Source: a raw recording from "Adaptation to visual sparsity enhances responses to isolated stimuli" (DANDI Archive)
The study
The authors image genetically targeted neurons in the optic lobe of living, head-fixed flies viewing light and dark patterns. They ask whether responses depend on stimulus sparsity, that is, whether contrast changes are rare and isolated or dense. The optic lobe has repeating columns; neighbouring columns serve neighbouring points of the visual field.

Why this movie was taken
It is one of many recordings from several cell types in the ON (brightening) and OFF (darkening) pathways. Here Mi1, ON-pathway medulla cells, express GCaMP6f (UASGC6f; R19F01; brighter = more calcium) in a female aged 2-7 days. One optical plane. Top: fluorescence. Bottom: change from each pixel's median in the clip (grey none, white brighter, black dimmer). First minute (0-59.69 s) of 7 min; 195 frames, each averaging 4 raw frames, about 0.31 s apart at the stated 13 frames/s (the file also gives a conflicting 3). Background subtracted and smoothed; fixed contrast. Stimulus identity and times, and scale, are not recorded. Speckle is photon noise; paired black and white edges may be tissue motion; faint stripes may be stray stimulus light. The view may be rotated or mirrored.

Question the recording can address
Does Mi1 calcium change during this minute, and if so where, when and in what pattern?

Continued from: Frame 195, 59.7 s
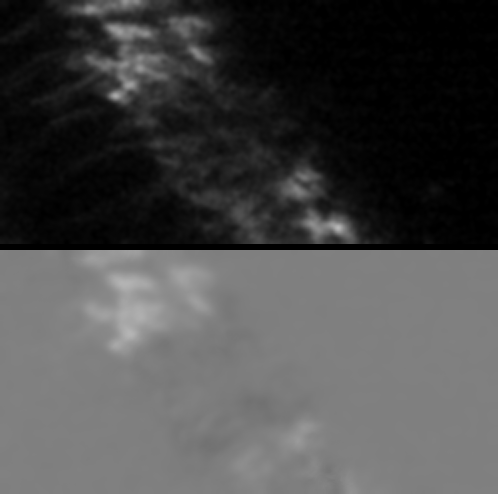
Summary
Mi1 neurons form a columnar map of visual space. In other work, brightening reduces glutamatergic inhibition from L1, with GABAergic inhibition also contributing to ON responses (PMC6845231); Mi1 depolarises, its calcium rises and its output reaches T4.

Here, two whole-map rises (0.3 and 4.3-4.6 s) were followed by nine ordered calcium sweeps that alternated in direction. From the neurite-rich end to the far tip they came at 7.1-7.7, 19.7-20.3, 31.7-32.3, 44.0-44.9 and 56.0-56.6 s; from the tip to the neurite-rich end at 12.6-13.5, 25.2-26.2, 37.2-38.2 and 49.8-50.5 s. Peak calcium passed from end to end in roughly 0.4-0.6 s, and sweeps were 5.6-6.8 s apart.

Between them, calcium stayed high over much of the map from about 8.6 to 20.3 s, more than three times the level at 2-4 s, and small groups of columns responded at 23.1-25.2, 27.7-31.1 and, weakly, 52.6-55.4 s. Activity was building again at the neurite-rich end at 59.7 s. All times assume 13 frames/s; at 3 frames/s they would be 4.3 times longer.

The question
The movie answers it largely for where, when and in what pattern within the plane. Mi1 calcium changes across the whole map (4.3 s), in successive columns (31.7, 32.0 and 32.3 s; 37.2, 37.5 and 37.8 s), in narrow strips crossing the band (28.0 s) and as a sustained regional elevation (10-19 s). Matched changes in arbors on both margins and in neurites, then recovery, support calcium over bleaching or stray light. Amplitudes are less certain because tissue shifts and refocuses, especially at 7.1, 8.6-8.9 s and at the tip. Below-median arbors do not establish inhibition. Without stimulus identity, the movie cannot assign responses to brightening, sparse or dense contrast, or adaptation.

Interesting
1. The sweeps repeat every 24.4 s: those centred at 7.5, 13.1, 19.9, 25.7 and 31.9 s recur at 31.9, 37.6, 44.4, 50.0 and 56.3 s in the same order. Mi1 cells in another fly of this dataset (rec_16123823) rose at nearly the same times from the start of its recording, including 0.3 and 4.3 s, whereas Mi1 in rec_16123932, with a different time course, did not. A looping stimulus explains this far better than spontaneous waves. Confidence is high that the sweeps are visually driven; what was shown is unknown. Test with the stimulus log and recording in darkness.

2. Alternate pairs of sweeps are weaker: those at 44.4 and 50.0 s add far less than those at 31.9, 37.6 and 56.3 s, and they come 0.2-0.3 s late against a strict half-loop. Dark features would do this if Mi1 responds when the trailing edge restores brightness; low-contrast features also fit the amplitude. Confidence is moderate for the pattern and low for the cause. Test by presenting light and dark bars separately.

3. The elevation from 8.6 to 20.3 s did not recur a loop later, so the repeated stimulus alone does not explain it. A change in the fly's state is a guess; a shift of focal plane, after the lurch at 8.6-8.9 s, is not excluded, though the arbors keep their texture. Test with tracked behaviour and a calcium-insensitive reference marker.

4. Probable cell-body fibres brighten with their arbors (7.4, 13.2 and 31.7 s), so depolarisation may open calcium channels there too, rather than only near synapses. Confidence is moderate for the pairing and low for the mechanism. Test with single-cell labelling, voltage imaging and calcium-channel knockdown.

